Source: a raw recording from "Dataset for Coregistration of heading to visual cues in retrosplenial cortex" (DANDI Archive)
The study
The authors ask how retrosplenial cortex aligns the sense of heading with visual landmarks. Awake, head-fixed mice stand in an air-floated circular chamber with cues on its wall. A motor turns the chamber and the mouse walks with the floor, so its heading relative to the cues changes while its head stays still.

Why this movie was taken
It is one of many recordings, from a session in which wall cues were swapped between recordings (here, stripes). Male mouse SKKS088 (TITL-GCaMP6s, Slc17a7-Cre) expresses GCaMP6s, brighter when a neuron fires, in excitatory cell bodies and neuropil. Two-photon imaging (920 nm), one fluorescence panel; 1.45 µm pixels, field about 550 µm wide. The clip covers 0 to 53.7 s in 180 frames, about 0.3 s apart. Chamber still 0.0 to 3.8 s, then turning at about 20 degrees/s from 3.9 s; back at the starting heading at 21.5 and 39.0 s. Each frame averages 3 raw frames, binned 2x2 and lightly smoothed, with fixed contrast, so fast changes are blurred. No motion or bleaching correction. Lighting is not recorded; the view may be rotated or mirrored. The clip is an excerpt, not chosen for its content.

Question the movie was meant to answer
Does activity of individual retrosplenial neurons relate to chamber movement or to heading relative to the cues, and if so how?

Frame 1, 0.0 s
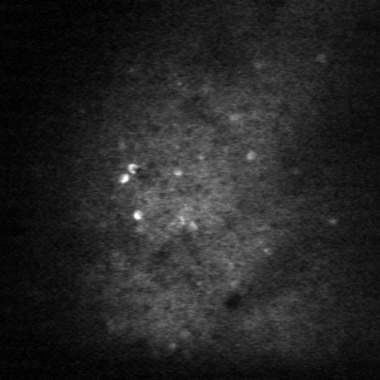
Retrosplenial cortex, filmed here in an awake mouse, combines visual, motor and head-direction inputs, and is thought from other work to help anchor the sense of heading to landmarks. Its excitatory neurons carry GCaMP6s: spikes open voltage-gated calcium channels, calcium binds the sensor, and the soma brightens over a few hundred milliseconds, then fades over a second or more, so each flash is a slow trace of a burst. Between the somata, a mesh of dendrites and axons, the neuropil, gives a diffuse glow that pools many processes.

The chamber is still, so this is the baseline before rotation. Most neurons are too dim to separate from the neuropil, which suggests sparse firing, while three somata on one side of the field and several fainter ones stand out. One of the three is a broken ring, as expected when the sensor fills cytoplasm but is kept out of the nucleus. A single frame cannot say whether these cells are firing or simply hold more sensor. Dark patches without signal are probably blood vessels.

Rotation will carry the mouse past the stripes about three times. A movement-related cell should change whenever the chamber turns; a heading-tuned cell should respond at the same heading each lap, roughly every 17.5 s.

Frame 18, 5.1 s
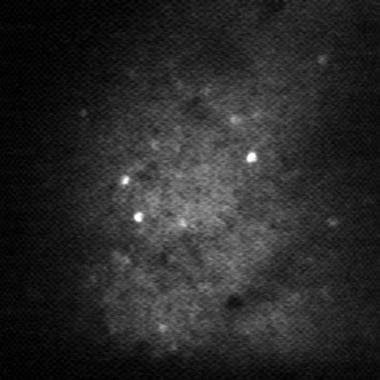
Individual neurons are firing in separate bursts, and most of this activity precedes the rotation, so the chamber's movement cannot have caused it. The ring-shaped soma loses most of its signal between about 0.9 and 3.3 s, while its immediate neighbour brightens around 2 s and then dims. Those opposite changes in adjacent cells argue against a simple focus shift. The ring cell's fade over a couple of seconds fits calcium being pumped out and unbinding from GCaMP6s after a burst, which suggests that its earlier brightness was activity rather than just high sensor content.

A soma on the opposite side of the field flickers up near 0.9 s, falls back, then is strongly bright by 3.3 s and still bright at 5.1 s. Its rise began before the chamber moved at 3.9 s, so onset did not trigger it, though rotation or heading could be sustaining it. The neuropil shows no clear step at onset. Only about 1.2 s, or 25 degrees, of turning has passed, too little to judge tuning.

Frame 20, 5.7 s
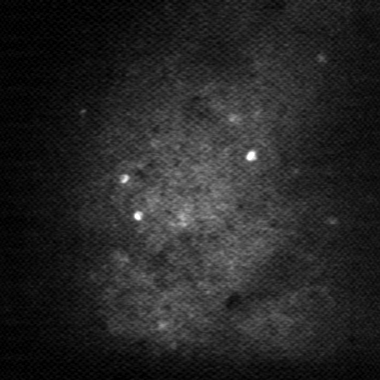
The same few neurons stay active as the chamber turns, and no new cell is clearly recruited, so by 5.7 s (about 36 degrees into the lap) the turning has not produced a visible population response. The soma that brightened just before rotation stays very bright. With GCaMP6s this could mean continued firing or slow decay from a strong burst, and its signal looks clipped by the display, which would hide a modest fall.

Across the field, the upper of the two bright somata keeps weakening and now shows a crescent around a darker centre, probably cytoplasm around the sensor-free nucleus. The tissue shifts by about 2 µm and the neuropil dims by about a tenth, so focus may contribute. But this soma has been falling steadily since about 4 s, before that shift, while the other bright soma barely changes. Slowing spikes and calcium clearance are therefore the likelier cause of its dimming.

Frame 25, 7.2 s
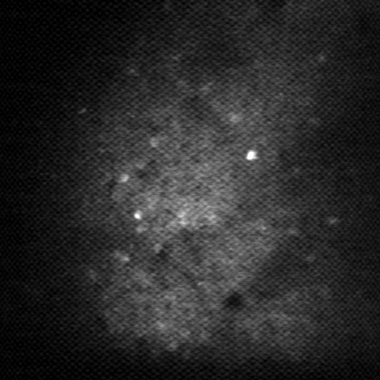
Activity is being redistributed among individual neurons as the mouse reaches about 65 to 70 degrees into the first lap. The already weakening soma keeps fading through 7.2 s, and the bright soma beside it follows, mainly after about 6.3 s. The nearby neuropil does not dim with them, so falling calcium, with firing slowing and GCaMP6s unbinding over a second or so, is the best explanation.

The neuropil instead brightens by about a tenth within 0.3 s at 7.2 s, across most of the field. The tissue barely moves and the pattern of dark, unlabelled bodies stays the same, so this is probably a brief shared calcium rise in many fine processes rather than refocusing.

The soma across the field stays saturated about 4 s after its rise. Continued spiking probably sustains it, but clipping could hide a decline. A faint soma emerges around 6.3 s and persists, and weak spots appear near the fading pair by 7.2 s; these could be modest firing. Only the same headings on later laps can separate tuning from coincidence.

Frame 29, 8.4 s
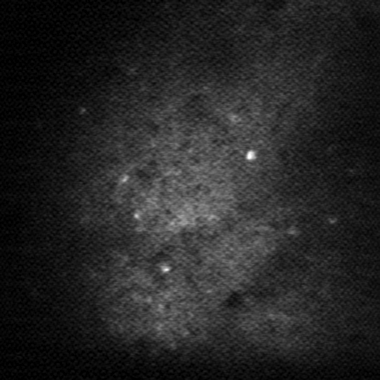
A previously silent neuron starts firing as the mouse passes roughly 75 to 80 degrees of the first lap. Its soma, indistinguishable from neuropil at 7.5 s, stands out at 7.8 s and is brighter still at 8.4 s. A rise within about 0.3 s followed by a slower climb fits a burst of spikes loading GCaMP6s with calcium. This is the first clear recruitment during rotation, and its delay of nearly 4 s argues against a response to movement onset. Heading, a passing stripe or chance all remain possible; a heading-tuned cell should fire again near 25.4 and 42.9 s.

The fading pair keeps losing signal, most clearly the soma that was brighter at 7.2 s, consistent with continued calcium clearance. The weak spots near them vanish, so they were brief or left focus. The neuropil also dims slightly, so a small focus change may contribute. The long-active soma looks slightly smaller at its saturated core, perhaps the start of its decline.

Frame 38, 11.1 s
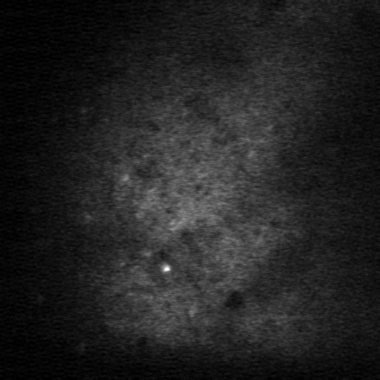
Firing passes from one neuron to another as the mouse turns to about 145 degrees of the first lap. The long-active soma finally quiets: it loses over half its signal between 8.4 and 9.6 s and nearly matches the neuropil by 10.8 s. Since calcium and GCaMP6s clear here within about 2 s, its roughly 5 s of brightness probably needed repeated spiking, not slow decay from one burst.

The recruited soma moves the opposite way, climbing until about 9.6 s and staying bright to 11.1 s, which suggests continued spiking. The lower cell of the fading pair is lost in the neuropil by about 10.2 s, while its neighbour stays faintly visible.

The pattern of dark, unlabelled bodies changes around 8 to 10 s, the tissue shifts by about 2 µm, the neuropil dims by about a tenth and several peripheral somata fade together. The imaged plane has therefore probably moved, which may have hastened the long-active cell's loss, so its silence during turning is only weak evidence against a rotation-driven cell. If heading drives it, it should be bright again near 21 to 26 s.

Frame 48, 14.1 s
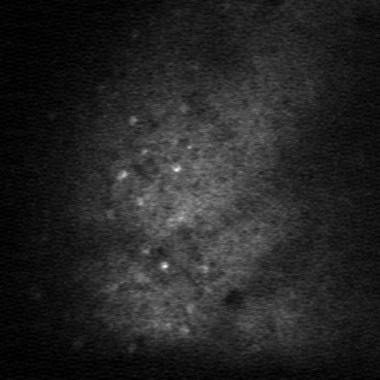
Several neurons become active almost together, the broadest recruitment so far, as the mouse turns from about 145 to 210 degrees of the first lap. A soma that was faint at 12.6 s is distinctly brighter by 13.2 s. It is the upper cell of the pair that faded earlier, and it was already bright before the chamber moved. A second one farther into the field goes from weak at 13.5 s to among the brightest at 14.1 s, with several dimmer somata appearing around them. Such staggered onsets fit calcium entering individual firing cells. Chamber movement began about 9 s earlier, so onset cannot explain them; shared heading, stripe input or a change in behaviour could.

Part of this may be focus: the tissue shifts by up to about 5 µm from 12.9 s, the neuropil brightens by nearly a tenth, and some faint peripheral cells vanish as others appear. The two strongest rises are the safest to read as firing. The previously recruited soma dims somewhat by 12.6 s but persists, suggesting weaker, continued spiking. Heading tuning predicts that the risers return near 30.5 to 31.6 s.

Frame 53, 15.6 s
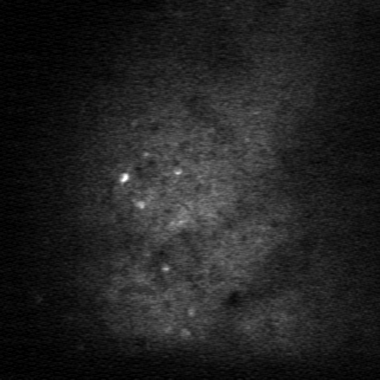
Three neighbouring neurons reach their brightest in turn, so the group recruited earlier is not firing as one unit as the mouse turns from about 210 to 240 degrees. The most central soma peaks around 14.4 to 14.7 s and is clearly weaker by 15.6 s. A second brightens at 14.7 to 15.0 s, then partly fades. The third, moderately bright until 15.0 s, jumps within about 0.3 s and stays near the display limit at 15.6 s, as expected when a new burst adds calcium on top of an already raised level.

These staggered peaks point to separate firing in each cell. The tissue has meanwhile moved back by about 5 µm, and several faint peripheral somata dim or vanish, so focus could explain those losses and part of the fades, but hardly the abrupt rise. The sequence might reflect neighbouring preferred headings, passing stripes or chance; if heading drives the third cell, it should surge again near 32.8 and 50.3 s.

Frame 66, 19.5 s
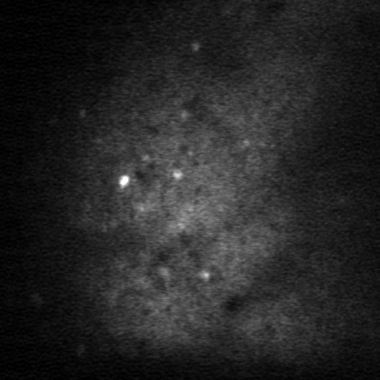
One neuron sustains its burst while its neighbours quiet, as the mouse turns from about 240 to 320 degrees. The cell that surged near 15.3 s stays at the display limit through 19.5 s. Since calcium signals in other cells here faded within about 2 s, roughly 4 s of brightness probably needs repeated spiking, though clipping hides any modest decline. If heading drives this cell, its field would be broad, spanning at least 80 degrees, yet it was also bright at the opening with the chamber still.

The soma nearest it among the earlier group fades by about 16.5 s, consistent with calcium clearance, while the cell just below, bright at the opening, weakly returns from 15.9 to about 17.5 s. Near the opposite edge of the neuropil another soma flashes at about 16.5 s and then decays, fitting a brief burst. The central soma weakens by 16.8 s, flickers, then rebounds by 19.5 s as another soma emerges lower in the field. Both late changes coincide with a tissue shift of about 5 µm, so renewed firing and refocusing are hard to separate. If the newcomer is heading-tuned, it should return near 36.4 to 37 s.

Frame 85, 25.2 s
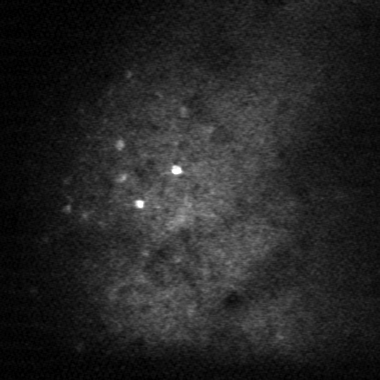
Neurons hand activity over as the mouse passes its starting heading (21.5 s) and turns to about 75 degrees of the second lap. The soma doubtful at 19.5 s was firing: it reaches the display limit by 20.4 s, then fades almost into the neuropil by about 24.3 s. The cell with the sustained burst clearly dims by 21.3 s, so rotation alone was not sustaining it.

The central soma nearly vanishes at 21.3 s, is very bright at 22.2 s, weakens at 24.3 s and rebounds at 25.2 s, which suggests repeated bursts. Having also peaked near 215 degrees, it is unlikely to prefer one narrow heading. A neighbour surges between 22.2 and 23.4 s and stays bright, best explained by its own spiking; its tuning predicts a return near 39.7 to 40.9 s, and the lower cell's near 37 to 38 s.

Two predictions fail. The cell that stayed bright through onset and the first 90 degrees or so of lap one is dark from 21 to 25 s, and the cell recruited near 80 degrees does not rebound by 25.2 s. The imaged plane differs from the opening, which could hide weaker responses, but neither cell shows a heading repeat.

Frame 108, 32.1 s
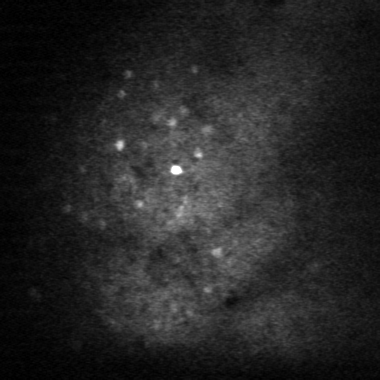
One neuron holds a strong burst while activity around it changes, as the mouse turns from about 75 to 220 degrees of the second lap. The most central of the two bright cells stays at the display limit for all 6.9 s, which probably needs repeated spiking. A thin process extends from its soma, clearest at 29.7 to 30.9 s, probably a dendrite filled with calcium by the same activity. Its response spans at least 140 degrees, so it cannot mark one narrow heading.

The other bright cell weakens by 27.6 s, rebounds within 0.9 s between 28.8 and 29.7 s, then fades clearly by 32.1 s, which suggests a second burst followed by calcium clearance. A small tissue shift near 28.8 s may deepen its dip.

Several dimmer somata emerge or brighten by 32.1 s, one of them within about 0.3 s at 31.8 s, near the headings of the first lap's broad recruitment. They are other cells, however: of the sites that clearly brightened at 13.5 to 15 s, none does so again here. This is a different group firing or coming into focus, not a group that repeats with heading.

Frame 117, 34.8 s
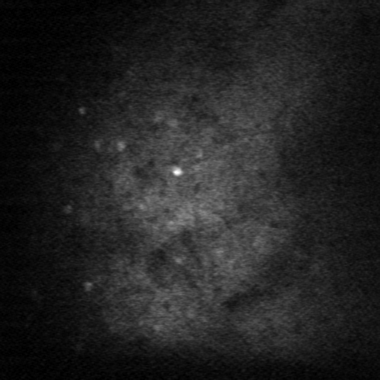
The neurons active at 32.1 s quiet down as the mouse turns from about 220 to 275 degrees of the second lap. The cell that held the strong burst finally declines: its saturated core shrinks from about 33.0 s and is clearly weaker by 34.8 s, still above the neuropil. Such a gradual fall fits slowing spikes and calcium clearing from GCaMP6s while the chamber keeps turning, so rotation alone was not sustaining it.

Many dimmer somata fade sooner, largely by 33.6 s, while a few peripheral ones appear by 33.9 s. The tissue shifts by about 3 µm and a dark, probably vascular, gap changes shape, so part of this turnover is probably a change of focal plane. One peripheral soma brightens by 33.0 s and dims by 34.2 s, more like a brief burst.

The first lap's third cell, which surged near 235 degrees and should have returned near 32.8 s if heading drove it, stays close to the neuropil level throughout. A shifted focal plane could hide a weak response, but a burst like its first one would have been obvious.

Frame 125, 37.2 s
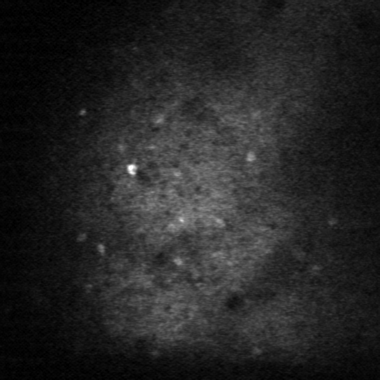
Activity passes to another neuron as the mouse turns from about 275 to 325 degrees of the second lap. The long-firing cell nearly reaches neuropil level by 36.9 s, consistent with calcium clearing after its spiking slowed. The ring-shaped soma beside the dark, probably vascular, gap returns, the same cell that faded soon after the start with the chamber still. It is faint from about 35.1 s, jumps at 36.6 s and is at the display limit by 37.2 s; the notch in its glow is probably its sensor-free nucleus.

At 36.6 s two other, widely separated somata brighten in the same frame, the neuropil steps up by about 7% and the pattern of dark bodies changes, so refocusing probably contributes to that jump. The near doubling at 37.2 s, with the neuropil steady, is safer to read as a burst of spikes. A soma lower in the field brightens by 35.7 s and weakens only partly by 37.2 s, fitting moderate, continuing activity.

The ring cell was silent at these headings in lap one, and the lap-one newcomer expected near 36.4 to 37 s stays dark, so both argue against heading tuning.

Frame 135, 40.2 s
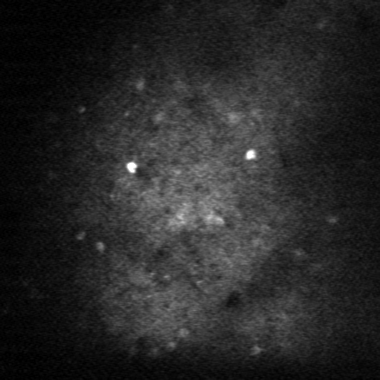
A second neuron joins the one already firing, so two widely separated cells are strongly active as the mouse completes its second lap (39.0 s) and turns to about 25 degrees of the third. The ring cell beside the dark gap stays at the display limit for all 3 s, which probably needs repeated spiking. Across the field, the neuron that was long active through rotation onset in lap one returns: it dips slightly at 37.8 s, then climbs from 38.1 s to the display limit by about 40 s. This climb over about 2 s suggests calcium accumulating over successive spikes.

Both cells were dark as the mouse passed the same starting heading at 21.5 s, so heading alone does not drive them, though the imaged plane then differed and now again resembles the opening one. The neighbour that surged early in lap two, expected near 39.7 to 40.2 s, stays near the neuropil level.

A soma lower in the field fades into the neuropil by 39.3 s, while one nearer the centre brightens until 39.6 s, then blurs. The tissue shifts by about 3 µm and faint peripheral somata appear by 40.2 s, so refocusing may contribute to these weaker changes.

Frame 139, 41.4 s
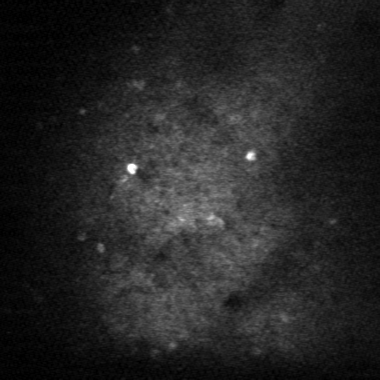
The two strongly active neurons begin to part ways as the mouse turns from about 25 to 50 degrees of the third lap. The ring cell beside the dark gap stays at the display limit, now for more than 4 s and about 85 degrees of turning, so it has probably kept spiking, although clipping would hide a modest fall. A short streak next to its soma stands out by 41.1 s and persists. It lies where the neighbouring soma shone in lap one, so it may be that cell's edge or weak activity, or a process of either cell coming into focus.

The neuron across the field passes its peak: its saturated core shrinks gradually from about 40.5 s, consistent with slower firing and calcium starting to clear, though it remains well above the neuropil. The tissue moves by about 2 µm while several faint peripheral somata dim and the neuropil weakens slightly, so a focus change may contribute. No new soma surges strongly.

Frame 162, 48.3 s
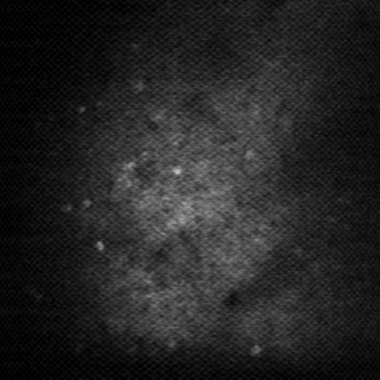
Activity passes to a third neuron, then all three quiet as the mouse turns from about 50 to 190 degrees of the third lap. A soma between the two active cells, hidden in the neuropil at 41.4 s, is faint at 42.6 s and at the display limit by 43.8 s. It then fades until 47.1 s, fitting a burst followed by calcium clearance. This is the central cell that held the long burst in lap two, when it was also bright near 100 degrees; it was silent at that heading in lap one. The neuron recruited near 80 degrees in lap one lies about 140 µm away and does not return near 42.9 s, so its heading prediction fails.

The ring cell beside the dark gap dims by 43.8 s, recovers at 45.9 s and nearly reaches neuropil level by 48.3 s, so rotation alone was not sustaining it. The neuron across the field fades by 43.8 s. Its near-loss at 45.0 s and return at 45.9 s accompany similar changes in faint somata and a bright streak, so refocusing probably contributes, perhaps also to the ring cell's recovery. A peripheral soma brightens within 0.3 s at 47.4 s, fitting a separate brief burst.

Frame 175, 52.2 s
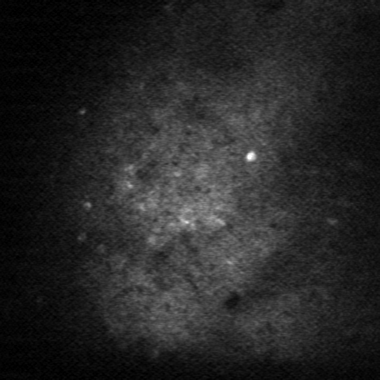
Activity passes from one neuron to another as the mouse turns from about 190 to 270 degrees of the third lap. The central soma, modestly bright at 48.3 s, reaches the display limit by 49.5 s, then fades almost into the neuropil by 52.2 s, as expected for a burst of spikes followed by calcium clearance. About 110 µm away, the neuron across the field, barely visible at 49.5 s, is clear by 50.4 s, at the display limit by 51.0 s and still there at 52.2 s, which suggests strong firing. One rises while the other falls, against a shared focus change.

The central cell also peaked near 220 degrees in lap one and was at the display limit at that heading in lap two, the nearest thing here to a heading repeat. But it burst at several other headings too, so it is not selective. The neuron across the field was silent at 235 to 270 degrees on both earlier laps, and the lap-one cell expected near 50.3 s does not return, so neither supports tuning.

Short bright streaks, perhaps dendrites, emerge deeper in the field while peripheral somata fade or appear, probably partly refocusing.

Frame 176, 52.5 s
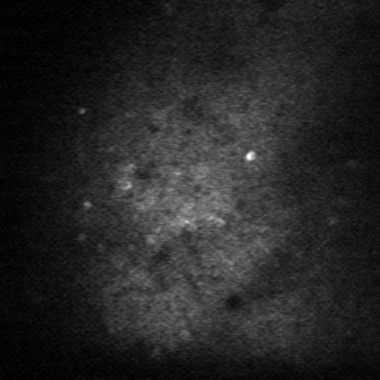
The active neuron keeps its high calcium as the mouse turns only about 6 degrees, to roughly 278 degrees of the third lap, and no other cell clearly starts firing. Its soma is still at the display limit 1.5 s after reaching it, with a slightly smaller core and a faint notch that may be its nucleus. This fits either continued spiking or the first part of a slow GCaMP6s decay, and 0.3 s is too short to tell them apart.

Elsewhere, a soma beside a dark gap now looks more like a broken ring, while the short streaks and some peripheral somata dim slightly. The tissue moves by about 1 µm and the neuropil barely changes, so a small change of focal plane explains these better than new firing. The active neuron is the one that was bright through rotation onset in lap one, and it was silent near 280 degrees on both earlier laps, so its present burst is not explained by heading alone.

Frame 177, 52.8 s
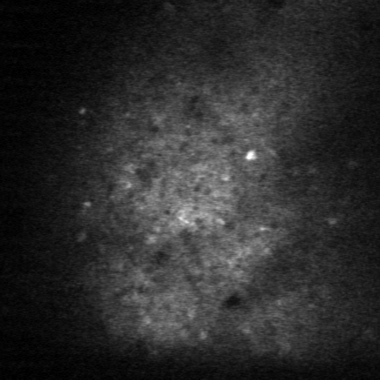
The neuropil brightens suddenly across the field at about 284 degrees of the third lap, probably a brief, shared calcium rise in many dendrites and axons. Within 0.3 s its displayed signal climbs by about 20%, the largest neuropil step of the recording. The tissue does not move measurably, and the pattern of dark, unlabelled bodies stays as similar as between ordinary neighbouring frames, so refocusing is an unlikely cause. The rise is patchy, from about 5 to 40% between regions, which argues against a simple change in illumination. Small spots in the middle and lower field and a thin oblique process near the centre, probably a dendrite, light up most; dark bodies look more distinct because the mesh around them brightens.

Neuropil fluctuations shared over at least 200 µm are known in mouse visual cortex (PMC5519560). A step, arousal or a common input could cause this one, and nothing recorded here separates them. The chamber has been turning steadily for nearly 49 s, so movement onset cannot.

The active neuron stays at the display limit 1.8 s after reaching it, which slightly favours continued spiking over early decay.

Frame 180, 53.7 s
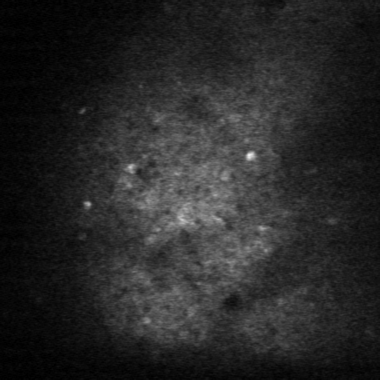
The shared neuropil rise subsides as the long-bright neuron probably begins to lose calcium, with the mouse at about 302 degrees of the third lap. The neuropil loses most of its gain within 0.9 s, as expected when calcium clears after a brief event. The bright soma keeps its saturated core through 53.4 s, then dims at 53.7 s; slowing spikes and GCaMP6s unbinding would fit, though the falling neuropil and a small tissue shift leave room for defocus.

Across the field, the ring cell beside the dark gap is only a faint arc at 53.1 s, clearly brighter by 53.4 s and still so at 53.7 s; a more peripheral soma rises with it. Both rise against falling neuropil, which suggests modest firing. However, the adjoining gap changes shape and the thin central process loses its sharpness, so refocusing may account for part of the rise.

The clip ends with somatic firing still sparse and shifting between cells despite continuous rotation, so movement alone cannot explain it. Followed by position, no strongly active cell repeated selectively at one heading, so tuning is unsupported here, though under three laps cannot exclude it.

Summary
Excitatory retrosplenial neurons fired sparsely, and activity moved between cells over seconds. Spiking admits calcium, GCaMP6s brightens, and the signal fades over a second or more as calcium is cleared.

Before rotation (0 to 3.8 s) a ring-shaped soma beside a dark, probably vascular, gap lost its signal, its neighbour briefly brightened, and a soma about 170 µm across the field began a burst. No new cell or neuropil step marked rotation onset. The soma across the field quieted by about 10 s, as a previously silent cell lit at 7.8 s and never clearly returned. Several neurons rose around 13 to 15 s; one of them, the ring cell's neighbour, stayed bright from 15.3 to 19.5 s. In lap two a central cell held its signal from about 25 to 33 s, probably through repeated spiking. The ring cell was strongly active again from 37 to 43 s, joined by the cell across the field; the central cell burst near 44 and 49 s, and the cell across the field again from 51 s. The neuropil mostly varied by a tenth or less, but jumped by about 20% at 52.8 s and largely recovered by 53.7 s. The imaged plane drifted, notably around 9, 20 to 22 and 36 to 37 s, which caused part of the turnover.

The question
The movie answers it partly for movement and gives no support for heading. Cells were active with the chamber still, none began firing at onset, and others started and stopped during steady rotation, so movement alone cannot explain these bursts. It could still modulate firing: retrosplenial angular-velocity cells in mice are driven mainly by vestibular input, with weaker visual drive (PMC8823706), and here the head stays still.

For heading, cells can be followed by position once drift is corrected. The cell across the field was bright over the first 90 degrees of lap one, dark there in lap two and bright at the start of lap three. The ring cell, fading before 3.3 s at a fixed heading, was dark at the start of lap two and saturated at the start of lap three. The first lap's recruit and long burster did not return at their headings. The nearest to a repeat is the central cell, raised near 210 to 220 degrees on all three laps, but it also burst at other headings. Among about 175 candidate sites none had similar heading profiles on every pair of laps. Fewer than three laps, clipping and focal drift mean weak or broad tuning cannot be excluded.

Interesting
1. Some neurons stay bright for 4 to 7 s, spanning 80 degrees or more, without repeating there on the next lap. This suggests persistent local activity or behavioural state more than fixed tuning. I am fairly sure the bouts are long but unsure of the cause. Stopping the chamber mid-bout, varying its speed and recording spikes would separate these.

2. The neuropil rise at 52.8 s appears within 0.3 s across the field, without measurable tissue movement, and decays within about a second. It probably reflects shared input or an arousal change; I am fairly confident it is calcium, not of its cause. Pupil, gait and local field recordings would test this.

3. The cell across the field and a dimmer soma about 150 µm from it rise and fall together throughout (correlation about 0.9), and both vanish while the plane differs from the opening one. They may share input or simply share focus. Confidence is low. A calcium-insensitive structural marker or volumetric imaging would distinguish these.

